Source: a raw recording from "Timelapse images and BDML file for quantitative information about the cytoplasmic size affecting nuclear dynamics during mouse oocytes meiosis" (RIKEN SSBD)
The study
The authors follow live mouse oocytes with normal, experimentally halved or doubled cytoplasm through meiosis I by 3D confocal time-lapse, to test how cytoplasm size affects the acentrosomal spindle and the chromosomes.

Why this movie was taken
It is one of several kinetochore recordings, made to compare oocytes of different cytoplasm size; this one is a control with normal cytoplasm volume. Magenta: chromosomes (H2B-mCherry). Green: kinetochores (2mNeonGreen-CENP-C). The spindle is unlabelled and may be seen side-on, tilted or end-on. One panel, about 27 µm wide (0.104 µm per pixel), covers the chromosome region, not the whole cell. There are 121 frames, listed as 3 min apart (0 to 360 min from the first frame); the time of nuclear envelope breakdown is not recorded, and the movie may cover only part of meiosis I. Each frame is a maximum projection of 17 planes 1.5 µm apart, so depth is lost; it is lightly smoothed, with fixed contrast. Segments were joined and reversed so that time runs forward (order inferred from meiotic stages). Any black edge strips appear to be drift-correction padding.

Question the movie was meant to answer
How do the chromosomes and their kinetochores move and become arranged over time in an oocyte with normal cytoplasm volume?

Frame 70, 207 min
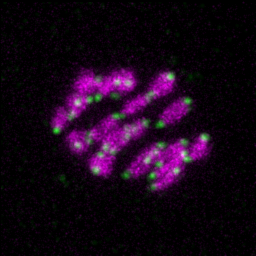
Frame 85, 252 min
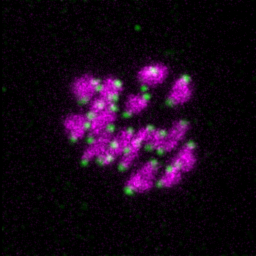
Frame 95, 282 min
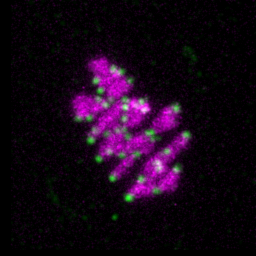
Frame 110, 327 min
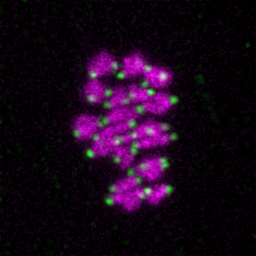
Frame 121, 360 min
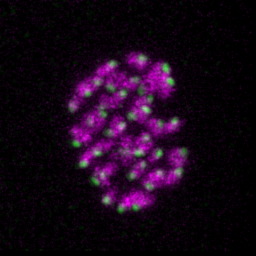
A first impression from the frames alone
The last frame shows many narrow bodies with paired kinetochore foci only about 1.5-2 µm apart along one axis, which simple anaphase does not fully explain. The notes read 360 min as anaphase I onset. The chromatin does change abruptly: broad bivalents give way to narrower, dimmer bodies with dark gaps. Yet several of these bodies, including ones at the belt's middle and left edge, appear to carry two CENP-C foci about 1.5-2 µm apart, lying along a similar direction. Separating homologues should each have one fused sister-kinetochore unit leading, with partners moving further apart, and sister foci would normally lie closer than this. Possible readings are early separated homologues overlapping in projection, a sudden tilt shortening intact bivalents, abrupt loss of tension before segregation, or early sister-kinetochore splitting. A segment-join error is also possible, because the time order was inferred. One terminal frame cannot choose between them.

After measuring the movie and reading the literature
Last frame catches chromosome pairs starting to separate
The sudden change in the last frame is most likely the ordinary moment when paired chromosomes come apart in the first meiotic division: four of the six recordings end with the same one-frame change, although the flattened images do not let us follow each pair apart.

What cannot be tested comes first. The decisive test, counting dyads and measuring homologue separation in 3D, needs the raw planes, and no frame follows this one. The reading below is an inference from projections.

The oocyte ends the movie with bivalents on a tilted metaphase plate. In the last frame the broad bivalents give way to more numerous, dimmer bodies with dark gaps. Chromatin peaks rise from 22 to 28, above all 120 earlier frames, though the best earlier frame had 26; mean brightness reaches its lowest value while total chromatin signal changes about 4%. The change is real.

The feature said to be odd, two kinetochore foci 1.5-2 um apart on one body, is present but not shown to be special. Chromatin-joined pairs at that spacing number 8, against 9.5 +/- 3.1 before, and all such pairs are at the level of random points (30 against 33, range 23-43). Planted pairs show that this second test is weak: ten real pairs would be found only 31% of the time. It cannot rule out an excess. The focus count stays at 41, which fits one fused sister unit per dyad and gives no sign of general sister splitting. The common axis of the pairs is the bivalent axis of the previous frame.

The strongest evidence is repetition. In 4 of 6 movies, this control and three halved-cytoplasm oocytes, the last frame and no other has the highest body count at three smoothing scales and the lowest chromatin brightness (images). The other two end on a compact plate and lack it. A chance tilt or a bad splice should not fall on the final frame of four recordings; series cut at anaphase onset would. That cut is inferred, but the same laboratory used anaphase I onset as its reference in earlier tracking. Ordinary anaphase I onset is therefore the best explanation (about 90%).

Some measurements did not help. Body width did not fall in this movie, and the loss of long chromatin-linked focus pairs, 25 to 12 here, did not hold in L9 or L10. The projection itself can create paired foci by overlap, and it hides the depth in which homologues may be parting.

The nearest work opened is PMC4507009, which tracked the same markers into anaphase I in 3D. PMC8629431 reports bivalents becoming dyads soon after anaphase I onset, with sister kinetochores splitting only after late telophase. Nothing new is established. A hint that single foci broaden at onset stands out against all earlier frames in only one movie, L2, and lies near the resolution limit. The source paper could not be read.

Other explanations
(1) Sudden tilt or rotation of intact bivalents (about 5%): step correlation 120-121 is 0.79, and 35 earlier steps are at least as low. None of those reorientations gave as many bodies or as low a brightness, and the change is terminal in four movies. Not directly tested in 3D.
(2) Segment-join or order error (about 1%): overall outline persists from 120 to 121, and the end state recurs in three other movies. Raw segment boundaries could not be inspected.
(3) Sister-kinetochore splitting to 1.5-2 um (about 1%): the focus count did not rise (41 and 41) and no pair excess was found, but that pair test would miss 10 real pairs about 70% of the time.
(4) Loss of tension with bivalents intact (about 2%): should shorten bivalents without raising body number; not excluded without 3D.
(5) Bleaching, focus change or motion blur (about 1%): one-step change, total red nearly constant; elongated foci share no common axis (R 0.14-0.35), against whole-field blur.

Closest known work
Nearest: PMC4507009 (opened, passages): 2mEGFP-CENP-C and H2B-mCherry in live mouse oocytes, 3-min interval, all kinetochores tracked in 3D from prometaphase to anaphase I. Same event and method; differs in having 3D tracks and studying age-related errors.
PMC8629431 (opened, passages): soon after anaphase I onset REC8 leaves arms and bivalents become dyads; centromeric cohesin persists and sister kinetochores split after late telophase I; sister spacing 0.39 um in metaphase I controls, 0.71 um after centromeric REC8 cleavage. Matches the conversion and argues against 1.5-2 um sisters.
PMC4755749 (opened, passages): human meiosis I sisters up to 1.7 um apart; young mouse oocytes generally show single spots.
Left as new: nothing established.

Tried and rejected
Median body width: unchanged in main, drop in L9 (1.60 -> 1.32 um). Nearest-neighbour focus distance: fraction under 1 um falls in main (0.39 -> 0.05), rises in L9 (0.31 -> 0.49), barely changes in L2 (0.36 -> 0.33); view dependent. Random-point null for 1.4-2.1 um pairs: no excess in 4 of 4, but power only 5-11% for 5 planted pairs and 39-56% for 15, so not used as decisive. Axis of elongated foci: none consistent. Focus elongation against the previous 20 frames gave p = 0.011 (main), 0.0012 (L9), 0.0000002 (L2), 0.062 (L10), but ranked against all frames only L2 stands out. Body count is unreliable in the earliest L19 and EFcon frames with diffuse chromatin. Searches for sister resolution at anaphase I onset gave no direct match.

